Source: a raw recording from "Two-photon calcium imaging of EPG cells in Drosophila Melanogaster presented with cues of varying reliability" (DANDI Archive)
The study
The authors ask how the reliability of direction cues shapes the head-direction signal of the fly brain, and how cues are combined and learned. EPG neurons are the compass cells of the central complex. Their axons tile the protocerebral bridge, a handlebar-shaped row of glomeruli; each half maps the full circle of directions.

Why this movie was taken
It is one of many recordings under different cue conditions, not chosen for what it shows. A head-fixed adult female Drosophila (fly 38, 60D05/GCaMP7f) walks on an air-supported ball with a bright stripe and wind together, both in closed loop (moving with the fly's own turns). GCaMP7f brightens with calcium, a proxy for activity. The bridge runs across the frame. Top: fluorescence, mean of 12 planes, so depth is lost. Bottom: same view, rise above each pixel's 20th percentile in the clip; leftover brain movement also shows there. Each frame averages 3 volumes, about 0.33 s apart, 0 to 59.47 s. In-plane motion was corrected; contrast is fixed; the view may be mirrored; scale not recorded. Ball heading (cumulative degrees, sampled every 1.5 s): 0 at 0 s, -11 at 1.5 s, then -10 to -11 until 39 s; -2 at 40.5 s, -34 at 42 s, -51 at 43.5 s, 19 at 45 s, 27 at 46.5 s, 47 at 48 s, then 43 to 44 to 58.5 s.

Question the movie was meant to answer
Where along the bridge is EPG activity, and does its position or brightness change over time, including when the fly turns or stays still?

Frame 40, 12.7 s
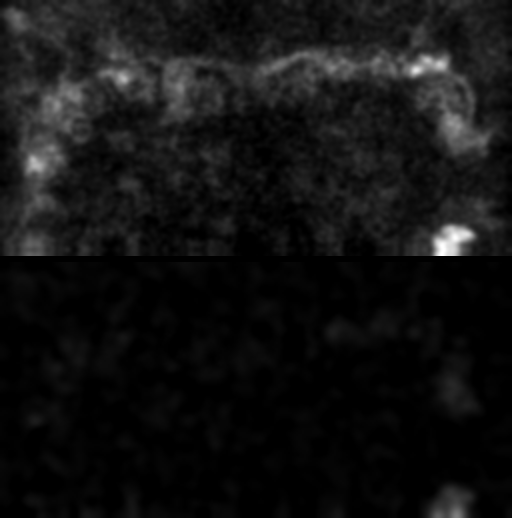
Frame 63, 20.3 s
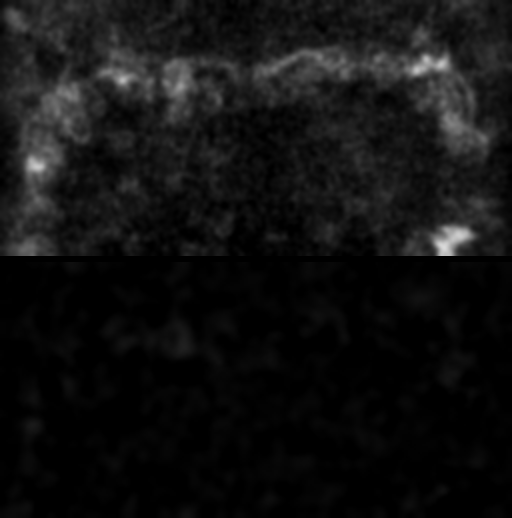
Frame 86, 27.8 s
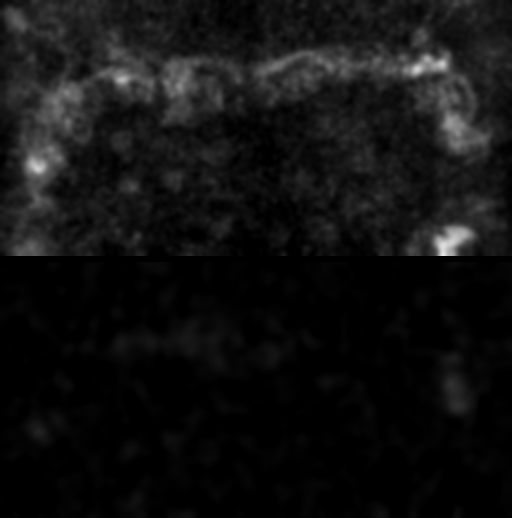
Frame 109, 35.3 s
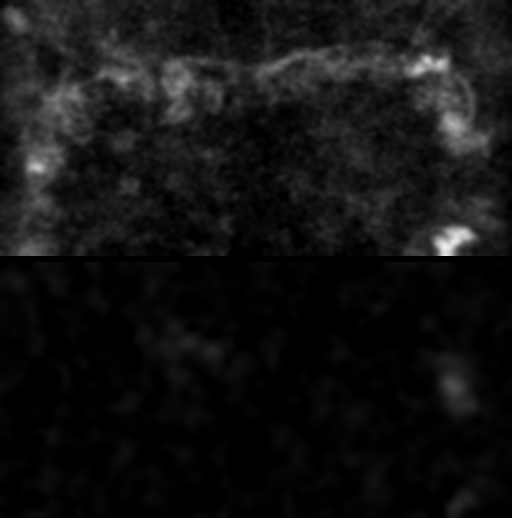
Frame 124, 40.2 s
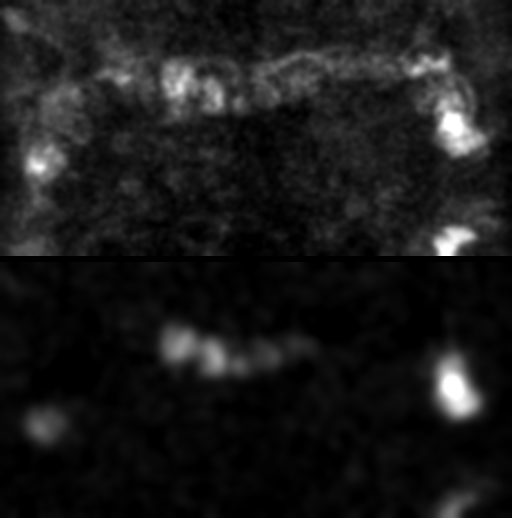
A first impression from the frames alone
The first bump may never have vanished: its glomeruli look brighter in raw signal during the first pause than after the bump moved away. Seen: from about 10 to 39 s the raw view keeps a bright focus in the outermost glomeruli of the second half and the outermost of the first. At 49 to 59.5 s, with the bump elsewhere, the same places look dimmer, most clearly in the second half. Inference: part of the 'resting' signal in the first pause may be a weak, stored bump that the 20th-percentile baseline removed. The two pauses would then differ less than the rise view suggests. Alternatives are suppression by the new bump in the last pause, bleaching or depth drift. The first half's inner glomerulus differs less obviously, so the case is incomplete.

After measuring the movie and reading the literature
A faded fly compass signal kept its place
In one pause of about 35 seconds in one fly, the glow of the compass cells faded to a small fraction of its earlier strength, but a weak, flickering trace probably stayed at the places where the signal flared up again when the fly next moved.

First, what is missing. A session-wide baseline cannot be computed from a 60 s clip. The next recording's baseline did not show the expected bump, probably because depth or gain differ. The strongest test did not cleanly repeat there. The claim therefore rests on one pause in one fly.

Compass cells mark heading with a patch of calcium in each half of the bridge. The fly stood still from about 2 to 39 s and the patch faded; it then turned, the patch flared, moved, and stayed visible through a second pause.

The observation is right. In 4 of 4 regions, raw signal is higher at 10-38.5 s than at 53-59.5 s, by 1.13 to 1.51-fold. Background and off-bridge landmarks did not fall, and the level was flat, so bleaching and slow decay are unlikely.

The interpretation needs a test without a baseline. The final bump lies opposite the first, so a baseline taken from it could invent a stored bump. Using only fluctuations within the first pause, the main pattern has the shape of the first bump (r = 0.89, p = 0.004), and does so in 3 of 3 thirds of the pause (r = 0.81-0.84). Fluctuations are largest at the old bump's places; in the final pause they are largest at the new bump, a positive control. The match to the first reappearance frames alone was not significant (p = 0.17).

A control narrowed the claim. Matching left-right places covary even away from the bump, and the old pair still covaries in the final pause. Pairing by itself proves nothing; the shape and size of the fluctuations carry the case.

Suppression by the new bump predicts that distant places dim when a bump appears. In 4 of 4 onsets in two recordings, none of 10 measurements fell more than 5%. Short windows and passing activity limit this test.

Could processing have made it? The 20th-percentile display hides the residual rather than creating it; the raw view shows it. Averaging 12 planes could hide depth drift. Averaging three volumes cannot create a 28 s level. The excerpt prevents a session-wide check. Motion correction left 0.03-0.05 px jitter in the pause.

Other movies: two flies kept bright bumps in short pauses, and one showed no match.

The source says the bump keeps its position at rest; I found no test of a faded bump. PMC5306390 reports, from Seelig and Jayaraman, that faded bumps return in place, and suggests storage outside calcium. What is added is one case where calcium probably kept the place. Whether it carries the memory, and whether it is continuous or re-ignited by small movements, is untested.

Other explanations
1) Suppression by the new bump explains the raw difference. About 0.12 alone, 0.3 as contributor. For: new bump antiphase; old places 12-34% lower in the final pause. Against: in 4 of 4 bump onsets in two recordings of this fly, distant glomeruli changed by -5% to +31% (10 region measurements, none fell more than 5%), including about 6 s of sustained bump (-2.1, -1.0, +0.2%). Limits: the main-clip window is 1.6 s; rises include passing-bump or wide activity; the second recording may already have been suppressed.
2) Bleaching or global decline: under 0.03.
3) Depth drift: about 0.06. In-plane landmarks stable; pattern bilateral. One inner glomerulus changes shape and the plane average hides depth.
4) Slow indicator decay: under 0.03; level flat.
5) General left-right wiring or shared noise makes paired glomeruli covary with no stored bump: about 0.15. For: other pairs and the old pair covary too. Against: dominant pattern and largest fluctuations sit at the bump phase in each third and move with the bump.
6) Brief re-ignition by small unseen movements: about 0.25 as a component. Heading is sampled every 1.5 s and forward motion is not given; the pattern survives leaving out 31-38.6 s.

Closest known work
Nearest opened: PMC5306390. It says, summarising Seelig and Jayaraman 2015, that the bump sometimes faded when the fly was stationary for long but typically reappeared in the same location, and suggests storage other than in intracellular calcium, such as subthreshold voltage. Same: fading and same-place return. Left as new: in this one pause weak calcium probably stays at that place, so calcium-silent storage is not required.
PMC12321575 (source, opened): stable bump at rest; no faded-state test found.
PMC5440168 (opened): bump amplitude varies with angular velocity; model of persistent activity; no long faded pause in passages read.
PMC8425968 (opened): model and behaviour of a bump held when the fly stops; no residual calcium measured in passages read.
PMC9729112, PMC10881393 (opened): no matching result in passages read.
Seelig and Jayaraman 2015 (PMC4704792) was not available, so whether it already shows a residual is unchecked.

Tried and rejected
- Phase decoding against 40-60 s or whole-clip baselines: resultant 0.98-0.99 but biased by the antiphase final bump.
- Baseline from the same fly's next recording: brightness ratios uneven (0.8-2.1), no expected bump; depth or gain probably differ.
- Left-right correlation as proof: rejected, since unstored pairs and the old pair also correlate. In single thirds the stored pair beats its shift null in 2 of 3.
- PC1 against first reappearance frames: p = 0.17.
- Baseline-free repeat in the second recording: 0-5 s, 18-29 s and 38.5-45 s pauses not clean; pair tests mostly not significant.
- Nulls are weak: shifts of smooth profiles and short windows give few independent samples.

